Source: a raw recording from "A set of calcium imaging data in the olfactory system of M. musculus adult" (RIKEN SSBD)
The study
Two-photon GCaMP imaging in living adult mice of sensory neurons, their axon terminals in olfactory bulb glomeruli, and mitral/tufted cells, comparing activity during nasal airflow (natural breathing, artificial sniffing or continuous flow) and during odors at several dilutions.

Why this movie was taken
It is one odor trial of many, guaiacol 1:1000 (dilution inferred from the file name), in a tracheotomized mouse with artificial sniffing, one cycle per 0.6 s (inferred). GCaMP3, brighter when calcium rises, is in mitral/tufted cells; the structures are inferred to be their dendrites in glomeruli. Both panels show the same 509 x 509 µm field. Left: fluorescence, gray, fixed contrast, lightly smoothed. Right: dF/F against the mean of 48-53 s, blurred; black no change, red +30%, yellow +80%, white +150% or more, blue -25%, cyan -50%. 88 frames, 0.429 s apart, 3-frame running mean, covering 39.9-77.3 s of an 81 s recording. Odor times are not recorded; onset near 55 s is inferred from signal timing in sampled trials of this series, and the end is unknown. No motion or bleaching correction. Single sniffs are not resolved; flicker or banding may be aliasing.

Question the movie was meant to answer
Does calcium in the mitral/tufted cell structures change around the odor period and, if so, where, when and in which direction?

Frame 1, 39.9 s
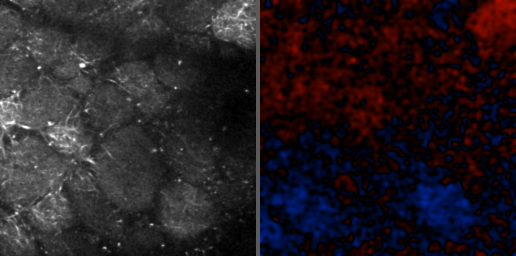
Mitral and tufted cells, the output neurons of the olfactory bulb, each send an apical dendrite into a glomerulus, where it branches into a tuft. Axons of sensory neurons expressing one odorant receptor converge there and release glutamate onto the tufts, while periglomerular and other local interneurons restrain them. Here GCaMP3 outlines the tufts as rounded, finely textured territories, packed side by side with darker borders; a few are much brighter and show individual branches, probably from higher expression or resting calcium. Bright strands between glomeruli are probably dendrites passing through.

Because the trachea is bypassed, a pump sets the nasal airflow. Airflow alone can drive this circuit, since many olfactory sensory neurons also respond to mechanical stimulation. Guaiacol should then add receptor-specific excitation in some glomeruli, and perhaps inhibition in others.

The bulb is now in its pre-odor state, about 15 s before the inferred onset, and calcium lies mostly within about 25% of baseline. One bright glomerulus at the field edge is modestly above baseline, and a round one on the opposite side is below it, so ongoing activity differs between glomeruli. The broader split into a raised and a lowered half follows the scan direction, so it may be sniff-cycle aliasing rather than a true regional difference.

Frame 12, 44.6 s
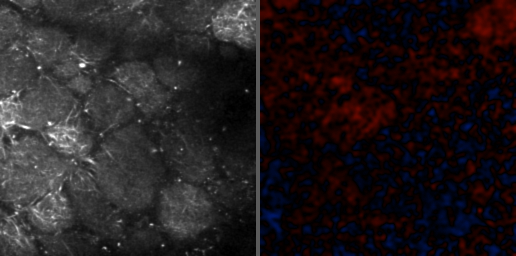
The mitral and tufted cells are still in their pre-odor state, with tuft calcium fluctuating around baseline and no sustained response. The bright edge glomerulus rises modestly and falls back several times. The large glomerulus on the opposite side goes from below baseline to above it and back, and the one near the centre is again slightly raised now. These swings partly follow glomerular outlines, as expected if the tufts in one glomerulus share sensory input and fluctuate together.

Airflow is the likely driver: a 0.6 s sniff cycle sampled every 0.429 s would appear as a slow rhythm of about 1.5 s, close to the spacing of the edge glomerulus's rises. Spontaneous activity or slight tissue motion could add to this.

The earlier raised and lowered halves did not persist, which favours aliasing. The round glomerulus also returned close to baseline, so its low value at 39.9 s probably reflected sniff phase rather than lasting low activity.

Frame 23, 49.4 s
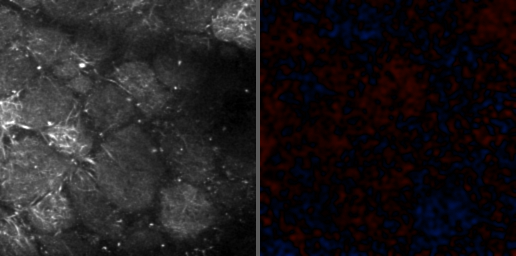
The mitral and tufted cells remain in their pre-odor state, about 5 s before the inferred onset. Tuft calcium keeps fluctuating weakly around baseline, and the tufts show no lasting change in GCaMP3 fluorescence. The rise in the near-centre glomerulus at 44.6 s was gone within a second, after passing briefly into the glomeruli beyond it near 45.1 s. The bright edge glomerulus fell back, rose again near 47.6 s and is only slightly raised now.

The round glomerulus dipped several times, recovered in between and is again slightly below baseline, while a glomerulus nearer the centre is slightly above. Such opposite shifts do not need glomeruli that follow the airflow at different phases. The phase of the flicker slips smoothly along the scan by about 260-270 degrees per frame, close to the 257 degrees expected if all tufts follow one 0.6 s sniff rhythm together and are merely scanned at different moments. This strengthens the case for airflow drive over slow spontaneous waves, although small true lags would still be hidden.

The calmer pattern since about 48.5 s is not evidence of quieter cells, because these frames contribute to the baseline itself.

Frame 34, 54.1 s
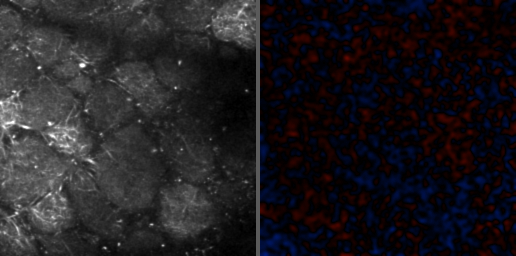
The mitral and tufted cells still show no odor response: about a second before the inferred onset, tuft calcium is close to baseline everywhere. The tufts on the side opposite the bright edge glomerulus dipped near 50.2 s, rose near 51.1 s, dipped again near 51.9 and 53.2 s, and are now mixed. The edge glomerulus dipped near 50.2 and 53.2 s and has recovered. The round glomerulus, low at 49.4 s, was near or slightly above baseline by 53.2 s and is only weakly lowered now.

Reversals this quick fit airflow-driven input seen through aliasing better than a lasting gain or loss of excitation, though spontaneous activity may contribute. The faint rise in the dim tissue beyond the large central glomerulus is no larger than this flicker, so it is probably not the start of a guaiacol response.

The current frame lies outside the baseline window, so its flatness is independent evidence that calcium has not yet shifted.

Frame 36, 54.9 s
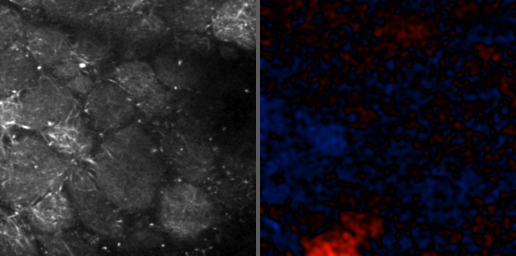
The odor response probably begins here: mitral and tufted cell tufts in a small group of dim neighbouring glomeruli, at the field edge next to the strand-rich ones, take up calcium abruptly. They were at baseline at 54.5 s and now reach roughly 15-30% above it, many times their earlier flicker of about 1-2%, as expected if guaiacol-sensitive axons have begun releasing glutamate onto particular tufts. Voltage-gated calcium channels and NMDA receptors probably carry much of the calcium entry. These tufts were dim at rest, so resting brightness did not predict responsiveness.

The rise grows toward the edge itself. If these are the last lines scanned, odor drive may have arrived partway through this frame, and these tufts could appear first because they were sampled last. The running mean also blurs the exact start and may understate the rise.

The bright, branched glomerulus farther inside the field and its neighbours dip by about 5%. Local interneurons could be inhibiting them, but the dip is close to the earlier flicker and spreads over areas already lowering at 54.5 s, so sniff aliasing remains likely. The faint rise in a small glomerulus across the field is equally uncertain.

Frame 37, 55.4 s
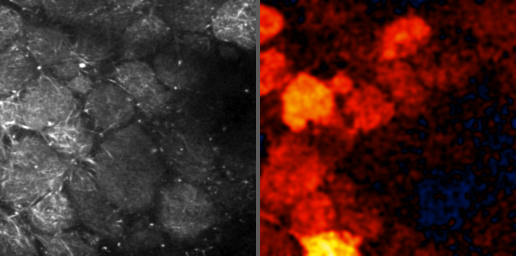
The guaiacol response now spreads to many glomeruli, within about one frame. Tufts in the first group rise steeply, to roughly 70-95% above baseline, and those in the large glomerulus beside the bright strands reach about 50%. Several others rise roughly 20-35%. Even the bright edge glomerulus and an elongated one nearer the centre gain about 10-20%. GCaMP3 brightens without a measurable shift of the tissue, and the rises follow glomerular borders, so the cause is probably receptor-specific glutamate release rather than motion. The differing sizes probably reflect how well each receptor binds guaiacol, along with local inhibition and GCaMP3 expression.

The large dim central glomerulus stays near baseline and the round one is about 2% below it, a dip no larger than earlier flicker, so inhibition is not shown. The branched glomerulus that dipped at 54.9 s is now about 8% above baseline, which weakens the inhibition reading there.

The first group's lead still needs caution: if it lies in the last-scanned lines, as its edge position suggests, it was simply sampled later within the previous frame.

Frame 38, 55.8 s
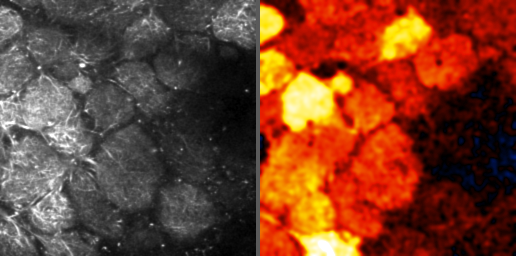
The guaiacol response is now both stronger and wider. The glomeruli that rose first keep climbing: tufts in the large one beside the bright strands go from about 50% to about 110% above baseline, and the edge group reaches roughly 125%. The large dim central glomerulus, nearly flat at 55.4 s, now joins at about 35%, and another dim one across the field climbs from about 10% to a similar level.

These late tufts rise within their own borders, and darker gaps still separate them from their neighbours, so calcium is probably not just scattered signal. Their receptors may bind guaiacol more weakly and need more odor, or excitation may reach the tufts more slowly through external tufted cells; the running mean hides the exact lag.

The bright edge glomerulus rises only to about 20%, so high resting fluorescence still does not predict responsiveness. The round glomerulus is now about 9% above baseline, which further weakens the case for inhibition there.

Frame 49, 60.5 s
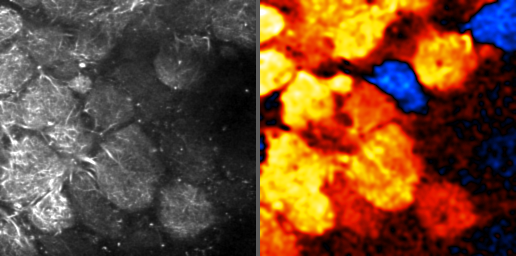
The mitral and tufted cells now split into glomeruli that stay excited, glomeruli that respond briefly and glomeruli that are suppressed. Most responders peaked near 56-57.5 s, some around 150% above baseline. Tufts in the bright edge glomerulus and in an elongated one nearer the centre rose to about 30%, fell through baseline near 58 s and then settled roughly 23% below it. This is much larger and steadier than the earlier flicker, keeps to glomerular borders and spares adjacent tufts, so motion is unlikely. It implies a tonic resting calcium, perhaps sustained by airflow input. Guaiacol could reduce the sensory drive or recruit GABA-releasing interneurons. In anesthetized and awake mice, suppressed calcium in these cells nearly always came with suppressed glutamate input [PMC8059884], so lost drive is at least as likely as local inhibition.

The first edge group falls from about 140% at 56.2 s to 44% by 57.5 s and is near baseline by 59.7 s. Another glomerulus peaks near 56.7 s at a similar height and is down to about 15%, perhaps through adaptation or delayed inhibition. The early strong glomerulus beside the strands declines to about 85%, and the broad one across the strands from it stays near 80%. The large central one reached about 70% at 57.5 s and is now near 60%. Their persistence argues against simple odor removal. The round glomerulus rose to about 25% by 57.5 s and holds there, so it is excited.

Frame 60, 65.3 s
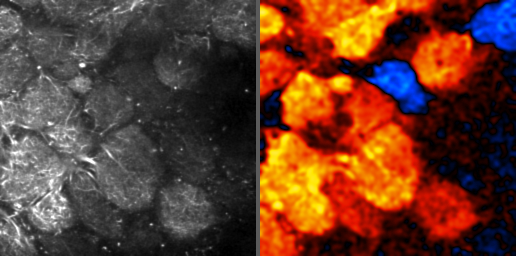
The mitral and tufted cells are now in a slow, uneven decline, with guaiacol excitation fading in some glomeruli and holding in others. Tufts in one dim edge glomerulus fall from about 100% above baseline to about 35%, and those in its inner neighbour, the early strong glomerulus, lose about a third, from about 85% to 56%. The broad glomerulus across the strands (about 80% to 62%) and the large central one (58% to 50%) lose less, while a few, including the round one, barely change. Such differences argue against bleaching alone. The fall over seconds is also slower than GCaMP3 itself, whose signal decayed in about 0.2 s in heart muscle cells [PMC4630588], so calcium is probably sinking gradually. Sensory neuron adaptation, weakening glutamate release or growing inhibition could each do this.

The two suppressed glomeruli stay about 24% below baseline, even as neighbouring excitation weakens. Whatever silences them is therefore sustained, either interneuron inhibition or loss of sensory drive. With no common drop across responders and no recovery from suppression, odor offset is not evident yet. A small patch between the edge glomeruli, excited at first, crosses baseline near 60.5 s and is about 10% below it from about 63 s, perhaps weak new suppression.

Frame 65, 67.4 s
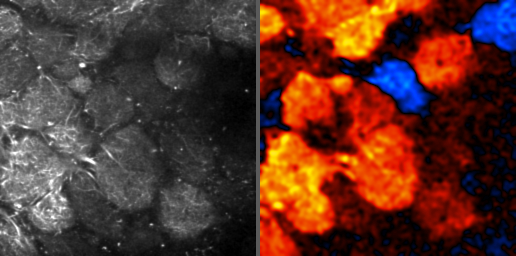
The mitral and tufted cells keep losing guaiacol excitation, and their tufts drop more sharply in several glomeruli in the last frame. Tufts in the dim edge glomerulus sink from about 35% to 13% above baseline. Those in the large central one hold near 50% until 67.0 s and then fall to 40%. Between 67.0 and 67.4 s the round glomerulus falls from about 21% to 15%, the dim glomerulus beside the elongated suppressed one from 32% to 23%, and the dim tufts below the central one from 22% to 10%. The broad glomerulus across the strands stays near 57%.

A near-simultaneous drop fits the beginning of odor removal, when sensory axons release less glutamate. A single frame could also reflect sniff aliasing added to adaptation, but most of the same tufts begin to fall within about half a second of this time in two other guaiacol trials, which makes an odor-locked change more likely. The two suppressed glomeruli remain about 25% below baseline, so their inhibition or lost drive has not yet lifted. The small patch between the edge glomeruli persists about 10% below baseline, which strengthens the case for weak new suppression.

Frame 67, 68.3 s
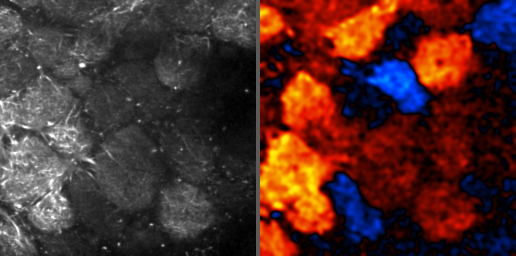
The mitral and tufted cells are probably entering the odor-off phase, but their glomeruli do not leave together. The sharpest fall is in a small glomerulus beside the early strong one: its tufts drop from about 53% above baseline to near zero in under a second. Those in the large central glomerulus drop from about 40% to 11%, and those in the dim one between it and the elongated suppressed one from 23% to baseline. This lasts about as long as the running mean itself, so the underlying loss of excitation may be nearly a step. Early and late responders both drop, the small glomerulus having risen quickly and strongly and the central one late, so sensitivity to guaiacol alone does not explain which tufts switch off.

The broad glomerulus across the strands stays near 57% and the early strong one near 43%, while the one next to the elongated glomerulus rises from about 32% to 38%, perhaps through released inhibition. That rise recurs in two other trials. Dim tufts beside the central glomerulus sink to about 10-15% below baseline, probably post-odor inhibition or lost drive.

Suppression eases in the bright edge glomerulus, from about 24% to 14% below baseline, but persists near 26% in the elongated one. The small patch is back slightly above baseline, so its dip was transient.

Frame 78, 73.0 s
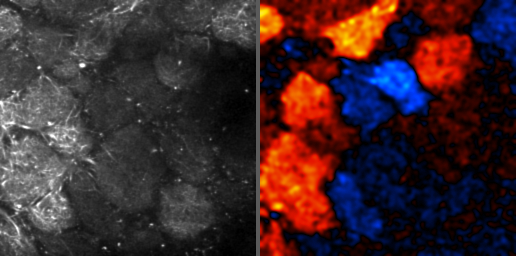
The mitral and tufted cells continue a staggered recovery that fits odor removal. The order does not follow response strength: the small glomerulus that was among the strongest responders is already about 9% below baseline, whereas the weakly excited round one faded slowly and only reaches baseline by about 72 s. The large central glomerulus reaches baseline by about 69 s and settles roughly 3% below it, shallow enough for bleaching or drift to explain. The dim glomerulus beside the elongated suppressed one sinks to about 9% below, perhaps through lingering inhibition or reduced airflow drive.

The broad glomerulus across the strands declines only from about 57% to 37%, and a wedge-shaped one at the field edge stays near 47%. This far outlasts GCaMP3's decay, so input probably persists there, perhaps from residual guaiacol on sensitive receptors or prolonged firing. In other mice, glutamate input to some glomeruli also returned slowly to baseline after the odor ended [PMC8059884].

The bright edge glomerulus is about 11% below baseline, whereas the elongated one stays near 27% below, so their suppression is probably separately controlled. The elongated one's excited neighbour now falls to about 26%, so any released inhibition at 68.3 s was brief.

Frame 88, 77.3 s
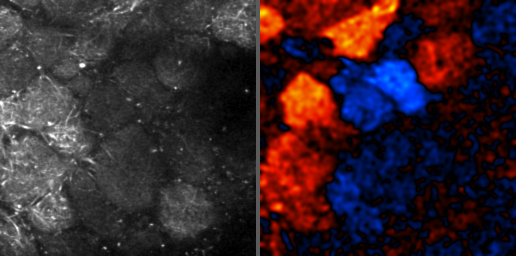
The mitral and tufted cells are still only partly recovered about 9 s after the probable odor offset, and their glomeruli are changing slowly. Tufts in the broad glomerulus across the strands slip from about 37% to 23% above baseline, the elongated suppressed glomerulus's excited neighbour falls from about 26% to 16%, and the wedge-shaped one declines from 47% to 40%. The early strong glomerulus dips to about 33% and ends near 42%, but that last rise could be sniff phase. GCaMP3's decay is too fast to explain such tails, so residual guaiacol or persistent firing probably sustains calcium there.

The elongated glomerulus stays about 26% below baseline, and its dim neighbour and the small glomerulus that switched off fastest are about 12-13% below, so reduced drive or inhibition also outlasts the odor. The bright edge glomerulus is about 6% below baseline, but its latest change is within flicker, and the round one is back at baseline.

Guaiacol thus probably evoked glomerulus-specific changes in both directions, with recovery incomplete here.

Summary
Mitral and tufted cells send tufted dendrites into glomeruli, where sensory axons excite them and local interneurons can restrain them. From 39.9 to 54.5 s, their tuft calcium only flickered around baseline. The flicker's phase slips along the scan as one aliased 0.6 s rhythm would, so it is probably shared airflow input. At 54.9 s a group of edge glomeruli brightened, and by 55.8 s most of the field was excited, some tufts by more than 100%.

Responses then diverged. The first edge group fell to 44% by 57.5 s and was near baseline by 59.7 s, while the large central glomerulus peaked at about 70% near 57.5 s and held about 50-60%. The bright edge glomerulus and an elongated one fell through baseline near 58 s and stayed about 24% below it. Excitation waned unevenly from 60 s. From about 67 to 69 s the central glomerulus, a small strong responder and several dim ones lost their responses quickly, probably at odor offset. At 77.3 s several glomeruli remained raised, and the elongated one remained suppressed.

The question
Yes: calcium changes strongly, in both directions, and the pattern differs between glomeruli. The 54.1 s frame shows the quiet baseline. Many glomeruli rise from 54.9 to 55.8 s, matching the inferred onset. Two are clearly suppressed from about 58 s, as 67.4 s shows, and recovery is incomplete at 77.3 s. Two other guaiacol trials of the same field repeat the onset, both suppressed glomeruli and the drop near 67-68 s, with closely similar maps, so these events are locked to the trial and not chance.

The movie answers where, when and in which direction clearly, but attribution to guaiacol only partly. Odor times are unrecorded, no blank-air trial was available, and single sniffs are unresolved. Shallow late dips may include bleaching or drift. Tuft signals also cannot separate mitral from tufted cells, or interneuron inhibition from lost sensory drive; work imaging glutamate found that suppressed calcium usually came with suppressed input [PMC8059884].

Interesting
1. The suppressed glomeruli recover differently: by 77.3 s the bright edge one is about 6% below baseline, the elongated one still about 26%. The other trials show the same split, with the edge one back at or above baseline. Airflow may sustain resting calcium that guaiacol removes through separate routes. The difference is clear, the mechanism a guess. Test by stopping airflow, blocking GABA receptors locally and imaging glutamate or sensory axons.

2. Adjacent glomeruli swap dominance. One near the edge is about 77% above baseline at 55.8 s but at baseline by 67.4 s, when its wedge-shaped neighbour, only 29% at 55.8 s, is still near 60%. All three trials show it. This could reflect receptor adaptation or lateral inhibition; strong lateral inhibition is reported to be scarce and to come from few glomeruli [PMC6367436]. The swap is clear, interaction uncertain. Test by silencing one glomerulus's input.

3. Strong responders end very differently. The small one falls from 53% to baseline within about a second near 68 s in this trial and equally fast in the others, whereas the broad one across the strands declines over 9 s to 23%. The early strong glomerulus varies between trials: about 86% at 60.5 s here, but 44% and 23% in the other two. Residual odor could explain lasting tails and adaptation across trials the variable one, if the file numbers give trial order. Test with recorded odor concentration, blank trials, shuffled order and longer intervals.

